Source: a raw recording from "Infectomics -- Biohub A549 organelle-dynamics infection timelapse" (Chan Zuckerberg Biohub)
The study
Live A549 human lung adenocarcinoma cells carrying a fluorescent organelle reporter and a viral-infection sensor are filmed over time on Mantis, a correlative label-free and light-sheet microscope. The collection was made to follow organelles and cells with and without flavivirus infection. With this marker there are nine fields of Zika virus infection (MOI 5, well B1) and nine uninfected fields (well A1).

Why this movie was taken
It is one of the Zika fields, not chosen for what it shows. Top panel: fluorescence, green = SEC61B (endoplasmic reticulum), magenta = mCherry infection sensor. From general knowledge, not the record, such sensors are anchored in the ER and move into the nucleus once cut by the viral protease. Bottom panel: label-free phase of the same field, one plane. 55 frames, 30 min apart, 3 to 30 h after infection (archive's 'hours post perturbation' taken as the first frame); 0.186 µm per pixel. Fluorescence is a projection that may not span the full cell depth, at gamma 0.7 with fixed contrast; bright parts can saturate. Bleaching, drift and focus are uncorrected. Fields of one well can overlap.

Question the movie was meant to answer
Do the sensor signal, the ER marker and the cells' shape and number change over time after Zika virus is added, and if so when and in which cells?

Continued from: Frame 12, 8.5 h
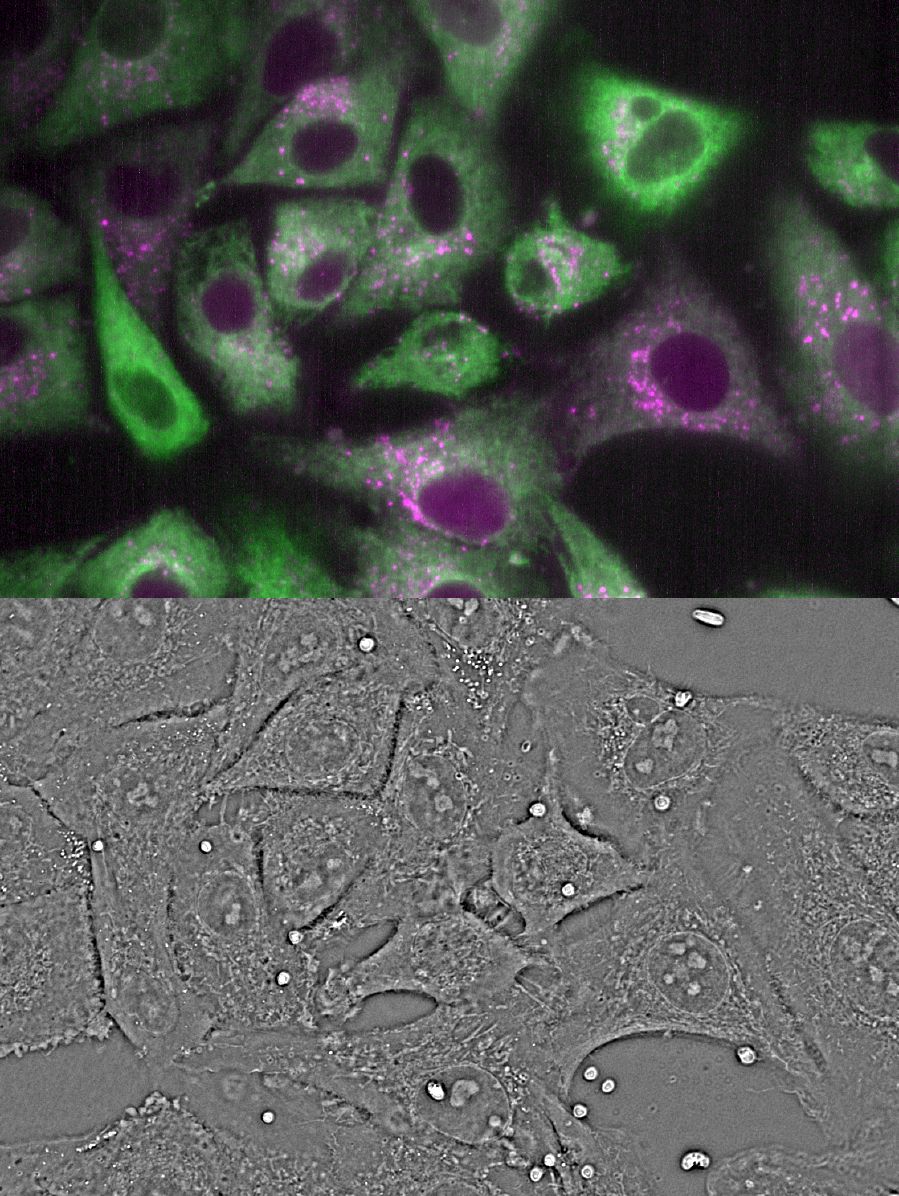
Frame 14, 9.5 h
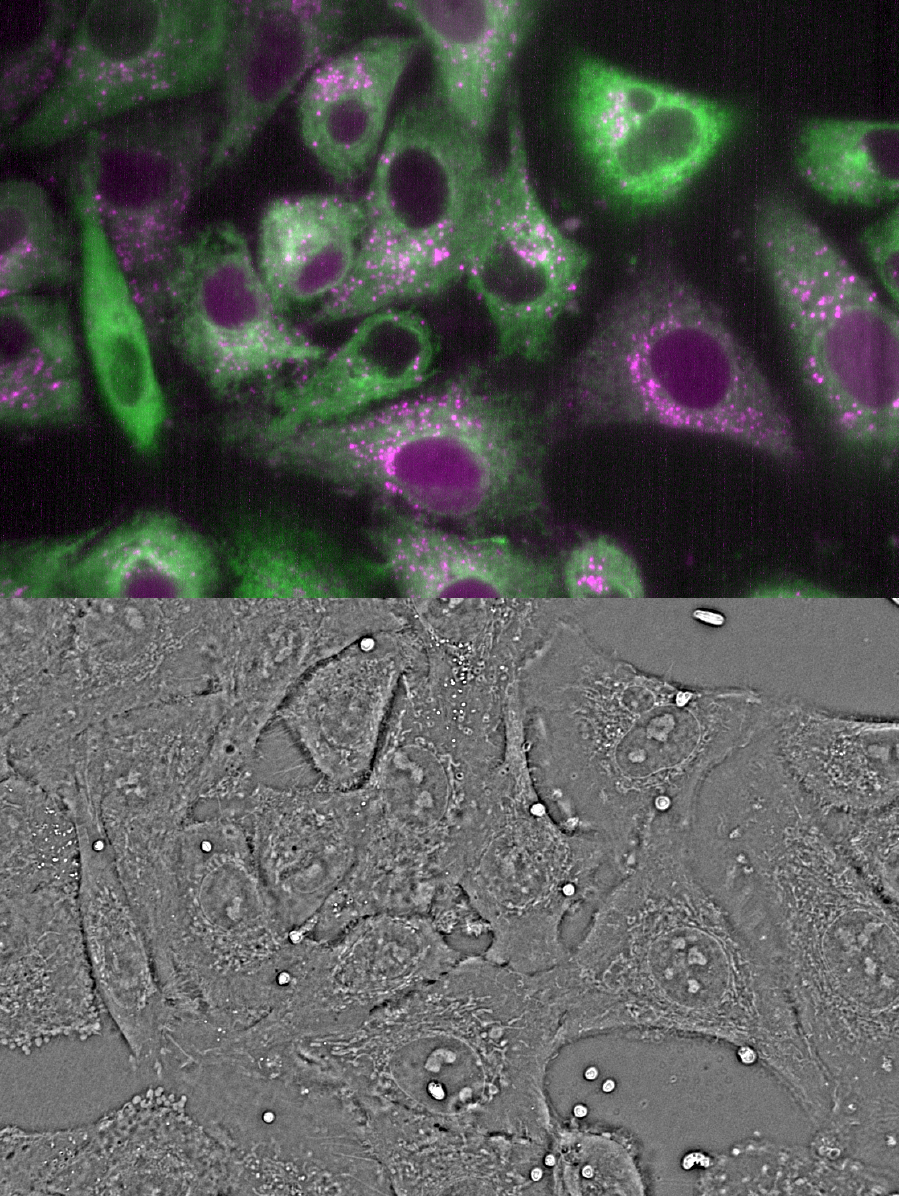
The two daughters are completing their return to interphase. By 9.0 h the lower one has a smooth, open dark nucleus rimmed by SEC61B, and by 9.5 h the upper one does too, as expected when ER membrane has re-enclosed the chromosomes and nuclear import swells the nucleus. The upper daughter sends a long arm upward and spreads a foot downward, while the lower stretches leftward. Both nuclei stay dark for mCherry.

Below centre, nuclear mCherry rises by about a fifth between 8.5 and 9.5 h, and the left-pair nucleus brightens proportionally more. These are the best candidates yet for sensor release, but both nuclei remain dimmer than their puncta-rich cytoplasm, which brightens as well, so focus or baseline leakage remains possible.

The small polygonal cell near the top abruptly withdraws its left corner between 9.0 and 9.5 h, leaving fibres across its old footprint in phase. Its nucleus looks smaller yet still intact, so this is contractile retraction, possibly early mitotic rounding. The lower-left teardrop cell narrows to a spindle.

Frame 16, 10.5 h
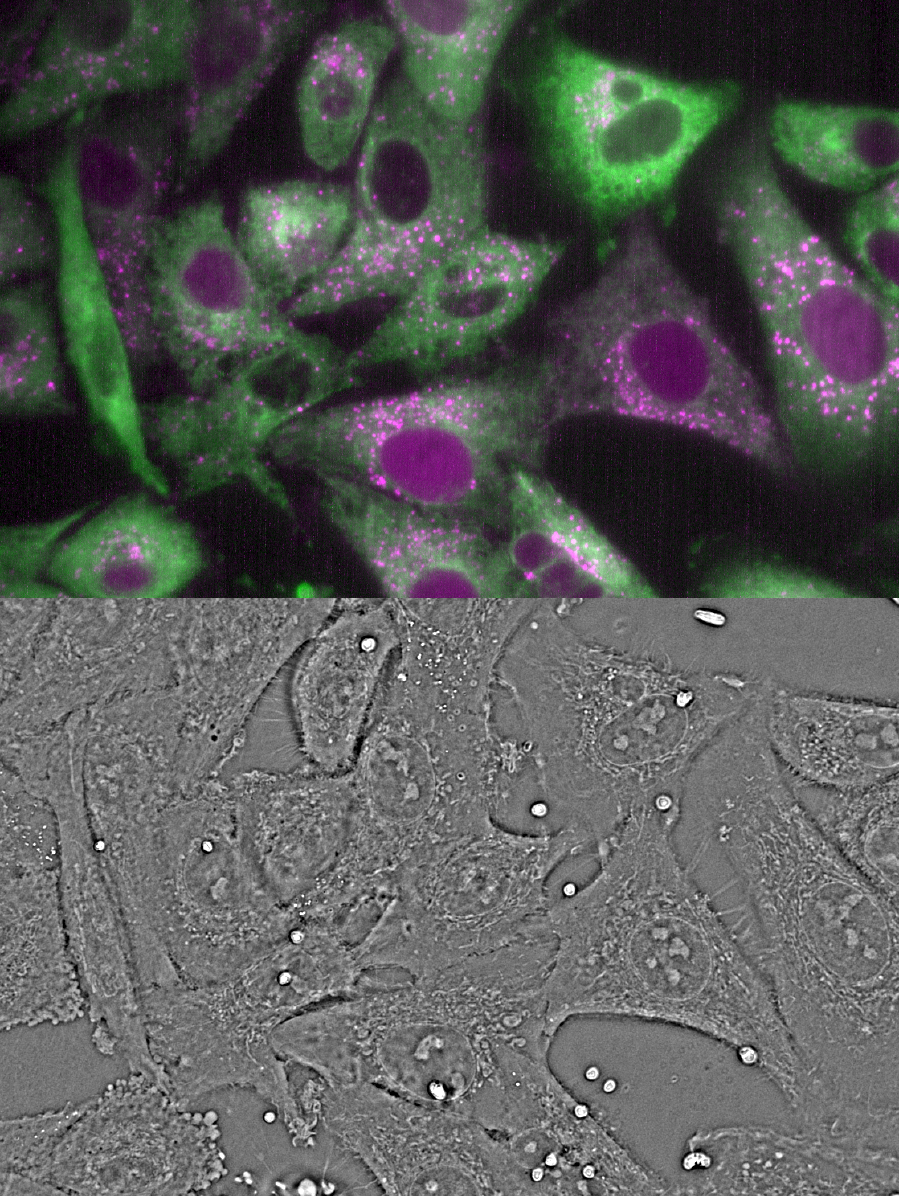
The two daughters are parting and migrating as interphase cells. The upper one retracts its long arm by 10.0 h and becomes a diagonal spindle by 10.5 h. The lower one thins out toward the lower left, mostly after 10.0 h, planting narrow feet as its SEC61B-filled ER opens into a loose network, probably as actin protrusion and new adhesions draw the ER outward. Both nuclei remain dark for mCherry, though ER now partly overlies the upper one.

At the lower edge, a broad flat cell abruptly withdraws after 10.0 h, leaving bare substrate and small fragments. Rounding, detachment or death could explain this, but its body is out of view. A neighbour entering there carries several round, mCherry-hazy compartments, possibly a lobed nucleus or micronuclei.

Below centre, nuclear mCherry rises by roughly another sixth while the surrounding cytoplasm hardly changes, a second hour of steady increase that favours sensor release. The ER veil is clearing from this nucleus too, so protease activity stays unproven. The small polygonal cell becomes a narrow oval with its nucleus still intact, weakening the mitotic-rounding idea for its 9.5 h retraction.

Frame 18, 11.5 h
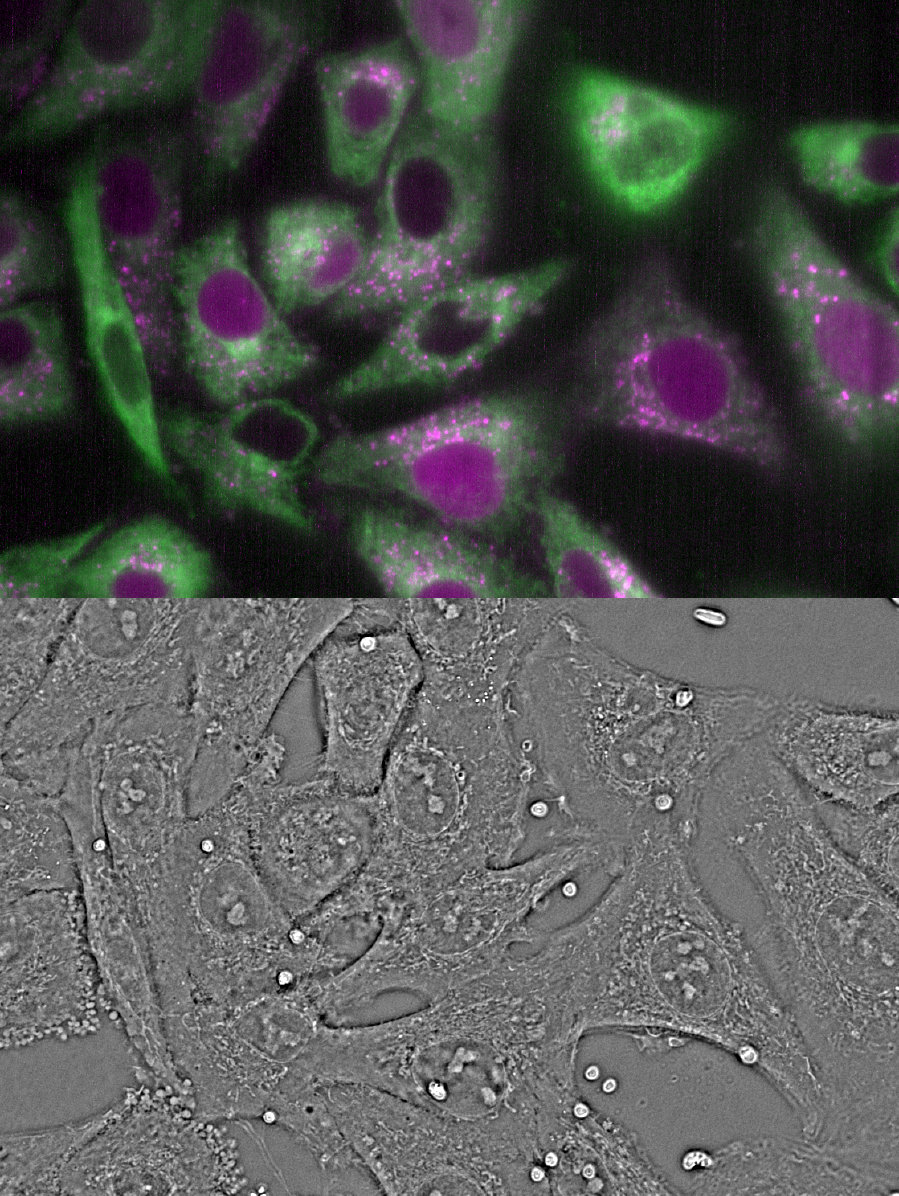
Several cells now show rising nuclear mCherry, consistent with sensor release, though viral protease activity is still unproven. The left-pair cell's nucleus brightens by about a quarter, its compact neighbour shows a hazy nucleus pressed against its right side, and the small polygonal cell's nucleus becomes more evenly hazy. Below centre the nucleus gains about a sixth and now roughly matches its own cytoplasm. The ER veil clears over some of these nuclei, but fluorescence across the field dims over the same hour, so refocusing alone is a weak explanation for nuclei that brighten.

Both daughters' nuclei stay dark. The lower daughter's ER resolves into a sharp rim around a rounder nucleus, while in phase a smooth lamella replaces its narrow feet, probably as actin protrusion fills between them. The upper daughter stretches toward the upper right, and ER indents its nucleus by 11.5 h, possibly through cytoskeletal pressure.

The small polygonal cell re-spreads its lower end, further weakening a mitotic reading of its 9.5 h retraction. The displacement shared across the field is probably drift, not migration.

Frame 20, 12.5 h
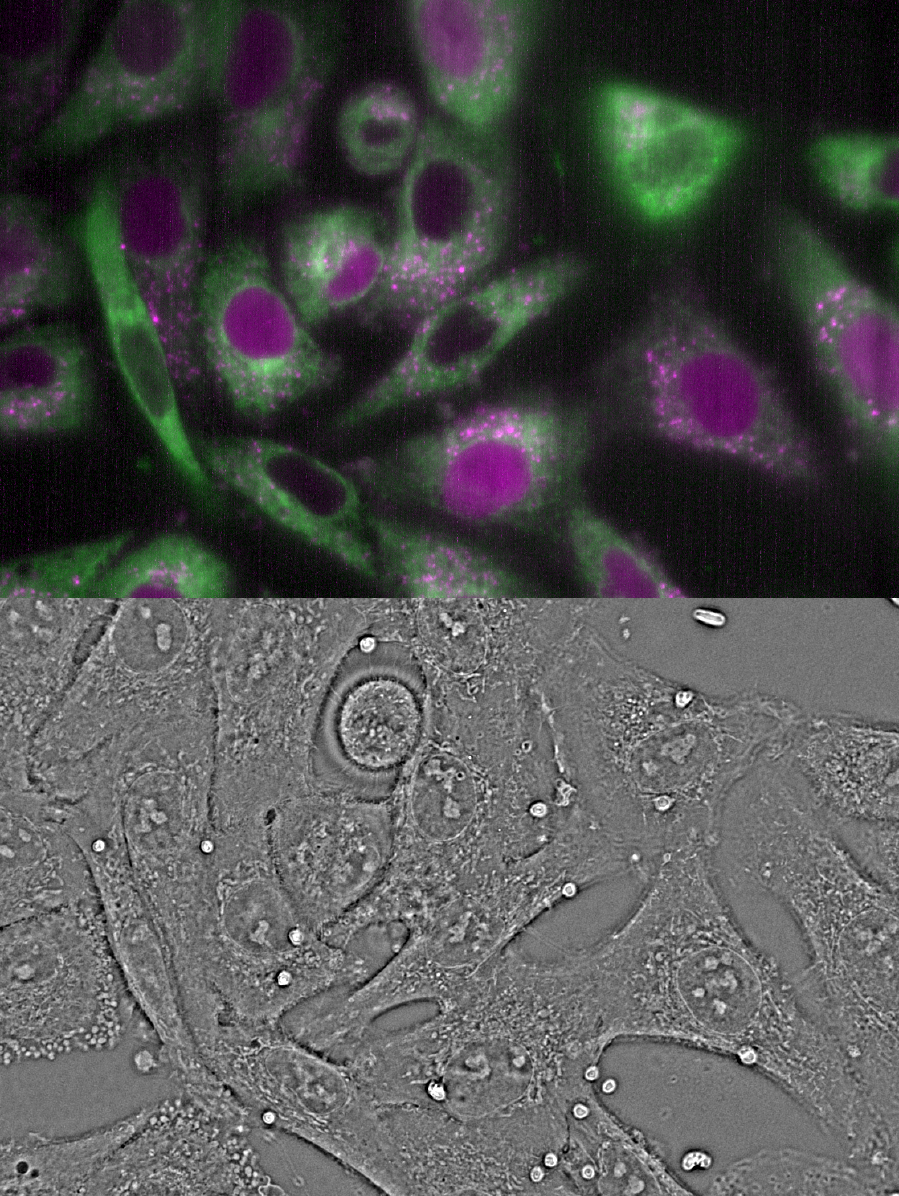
The small polygonal cell near the top has probably entered mitosis. By 12.0 h its sides draw into a smooth oval, its dark nuclear area becomes irregular, and much of the mCherry haze there is gone, as expected if the nuclear envelope opens and nuclear sensor mixes with the cytoplasm. By 12.5 h it is nearly spherical, standing within its old footprint in phase, with a SEC61B ring around a small dark centre, probably chromosomes excluding ER. Its smooth, unblebbed outline argues against death, though division is not yet seen. The 9.5 h retraction, made with an intact nucleus and followed by re-spreading, was probably unrelated.

The lower daughter becomes a spindle and its nucleus lengthens with it, probably under cytoskeletal tension. In the cell below centre, the left-pair cell and its compact neighbour, nuclear mCherry now exceeds the cytoplasmic level, while both daughters' nuclei stay dark. In an uninfected field at the same hour, the sampled nuclei remain dimmer than their cytoplasm. The crossing therefore favours sensor release over baseline leakage, although viral protease itself is not imaged.

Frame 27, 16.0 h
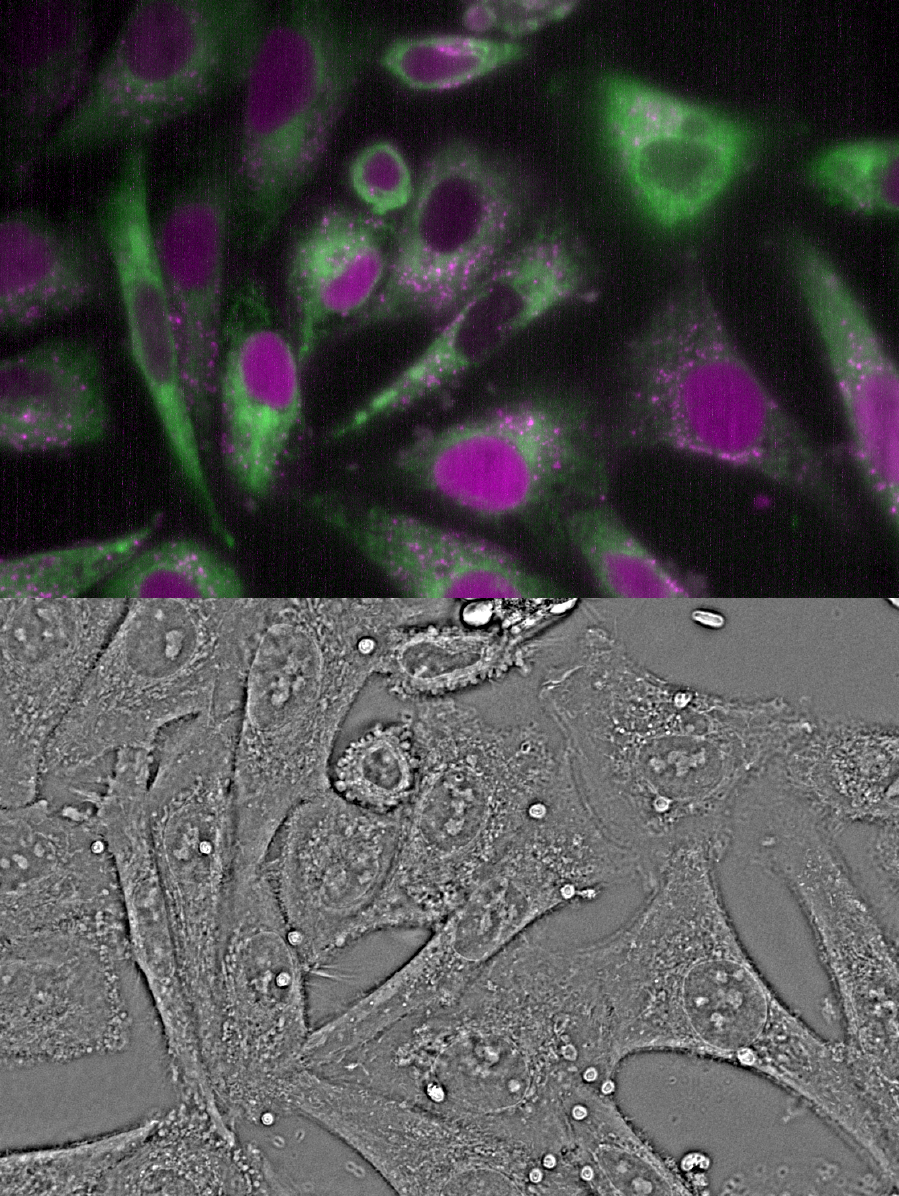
The small polygonal cell completes mitosis, confirming the 12.5 h inference: two daughters stand apart by 13.0 h, and by 14.0 h mCherry re-enters their re-forming nuclei. That suggests a soluble, nuclear-importable sensor pool. Unlike the first pair of daughters, which spread within an hour, the lower one is still round and knobbly-edged at 16.0 h, possibly from poor adhesion or stress. The upper one probably becomes the blebbed spindle above it.

Sensor release is meanwhile advancing: the left-pair nucleus gains about a third and reaches more than twice its cytoplasmic level, with smaller gains below centre and in the triangular cell at right, as cytoplasmic puncta become sparser. Puncta stay sharp in a dark-nucleus neighbour, making focus alone a weaker explanation. From about 14.0 h the left-pair cell also gathers dense SEC61B against the lower side of its nucleus, and by 16.0 h this fills its lengthening tail, perhaps early ER remodelling or simple crowding.

Between 14.0 and 14.5 h the broad, mCherry-hazy cell at the top edge collapses, leaving blebbed, phase-bright material. Death is likely, but its cause is unproven. The first division's upper daughter stays dark in its nucleus, while its sister migrates out of view.

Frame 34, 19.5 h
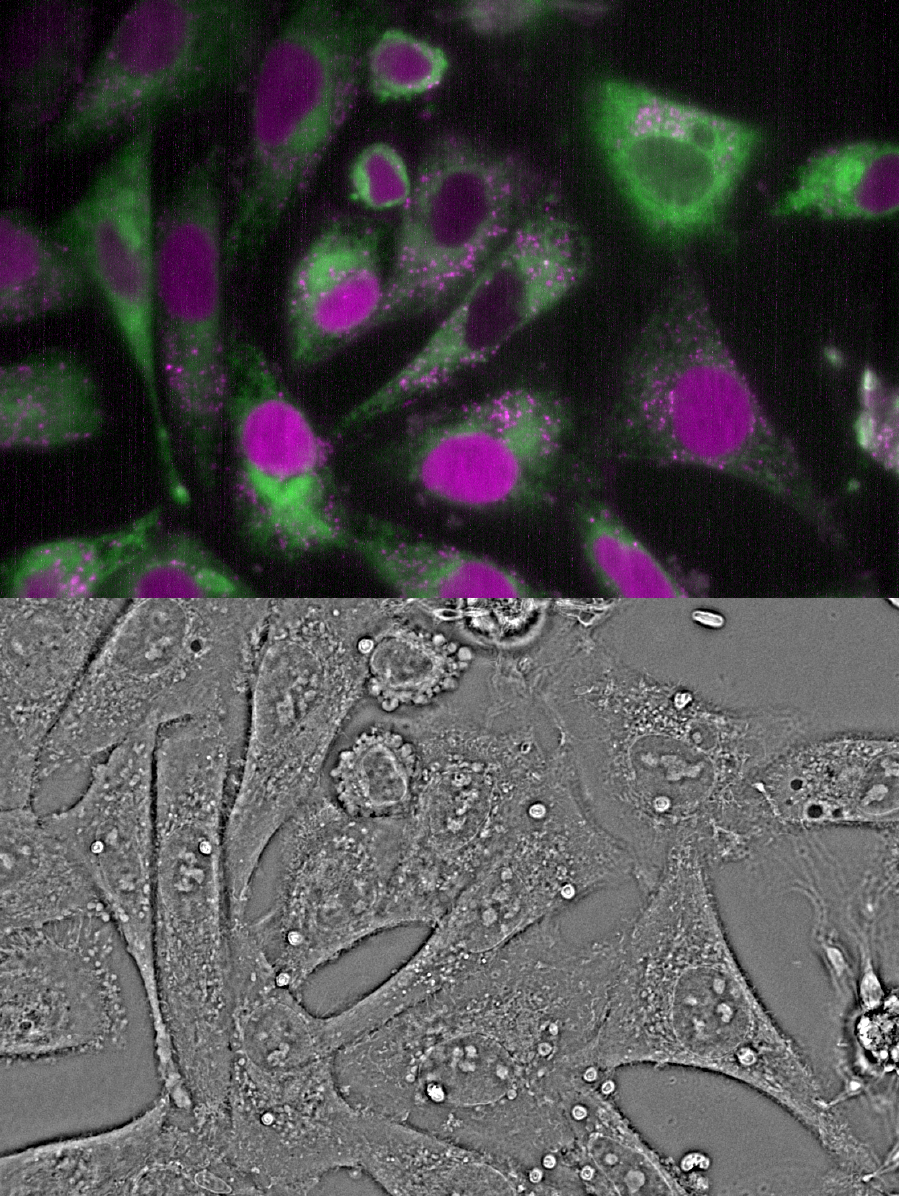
Protease release of the sensor is now the likelier reading in several cells. In the left-pair cell, now left of the slit, its compact neighbour above the slit and the cell below centre, nuclear mCherry reaches about three times the cytoplasmic level, a pattern not seen in sampled uninfected nuclei of this experiment. In the cell left of the slit, ER already dense under the nucleus at 16.0 h packs into a tight, V-shaped mass by 18.0–19.5 h while the ER above it thins to a sparse network. In Zika-infected HeLa cells, ER clusters gather beside the nucleus into replication compartments from about 16 h [PMC10754076], though cell shortening could also crowd ER here. The cell above the slit holds ER against a flattened nucleus as well, but it already did so near 9.5 h, so that is not clearly a response. The first division's upper daughter and the SEC61B-bright triangular cell still lack nuclear filling.

The long, mCherry-positive cell at the right edge collapses abruptly between 16.0 and 16.5 h, leaving retraction fibres and a phase-bright, blebbed remnant that does not re-spread. Death is likely, but virus-induced killing is unproven.

The second division's upper daughter shortens between 17.0 and 18.0 h; both daughters now stay small and blebbed with mCherry-filled nuclei, suggesting persistent cortical contraction or stress.

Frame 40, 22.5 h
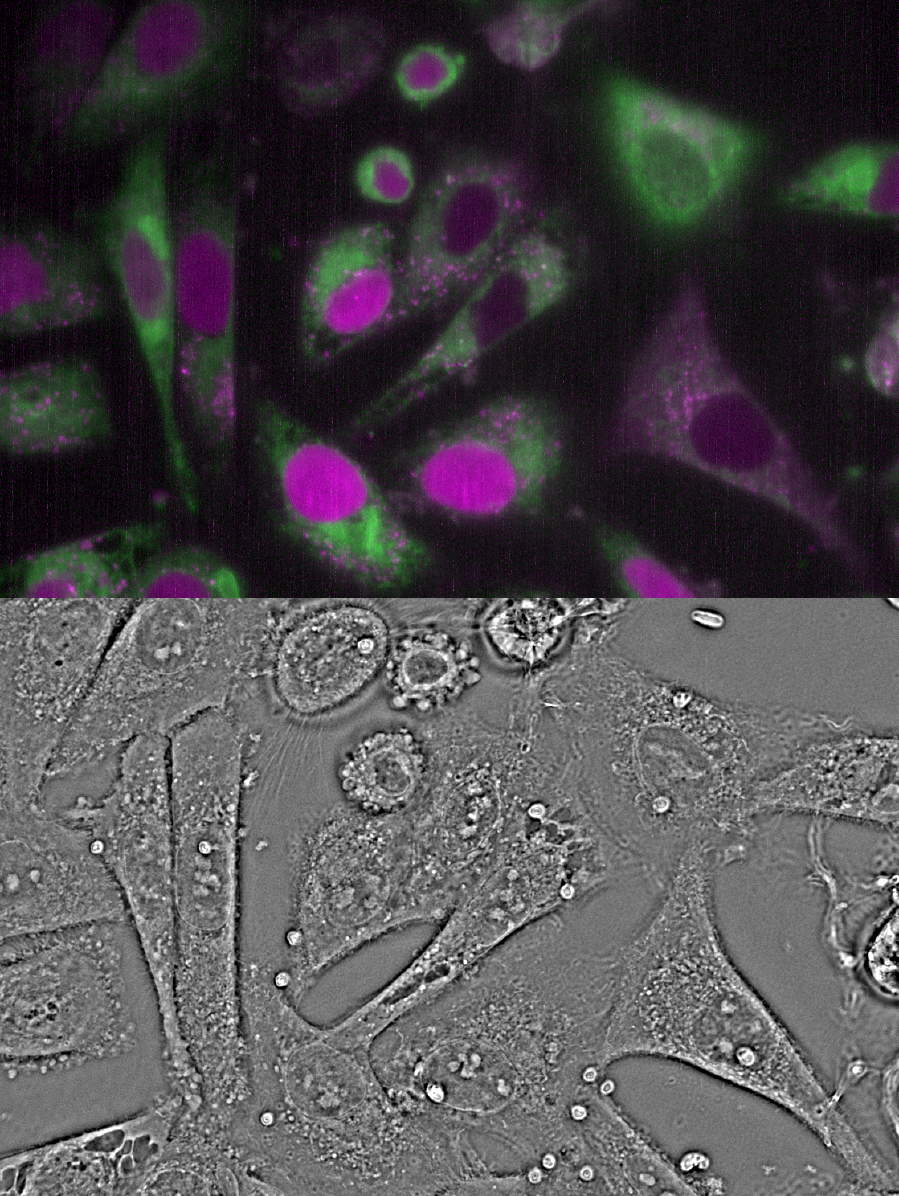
Two sensor-positive cells abruptly lose their nuclear mCherry, probably as their nuclear envelopes open at entry into mitosis. In the long cell near the top, mCherry falls in the nucleus and spreads faintly into the cytoplasm between 21.0 and 21.5 h, with SEC61B dimming too; the cell then pulls in and by 22.5 h is a large, smooth oval trailing retraction fibres. In the large triangular cell at right, nuclear mCherry drops about threefold between 22.0 and 22.5 h and fills the cytoplasm, while most of the cell's total signal remains. Its sharp nuclear rim fades in phase although nucleoli are still visible and the cell is still spread. Dispersal before rounding also preceded the second division, and retained sensor argues against a ruptured cell, but death is not excluded until division is seen. Such a fall need not mean recovery from infection.

The cell left of the slit and the one above it keep bright nuclei and dense perinuclear ER. By 21.5 h the first division's upper daughter develops vacuole-like clearings at its upper end, joined by 22.0–22.5 h by elongated ones in its lower arm, despite little nuclear sensor. Flaviviruses can induce vacuolation, but stress or membrane gaps are possible.

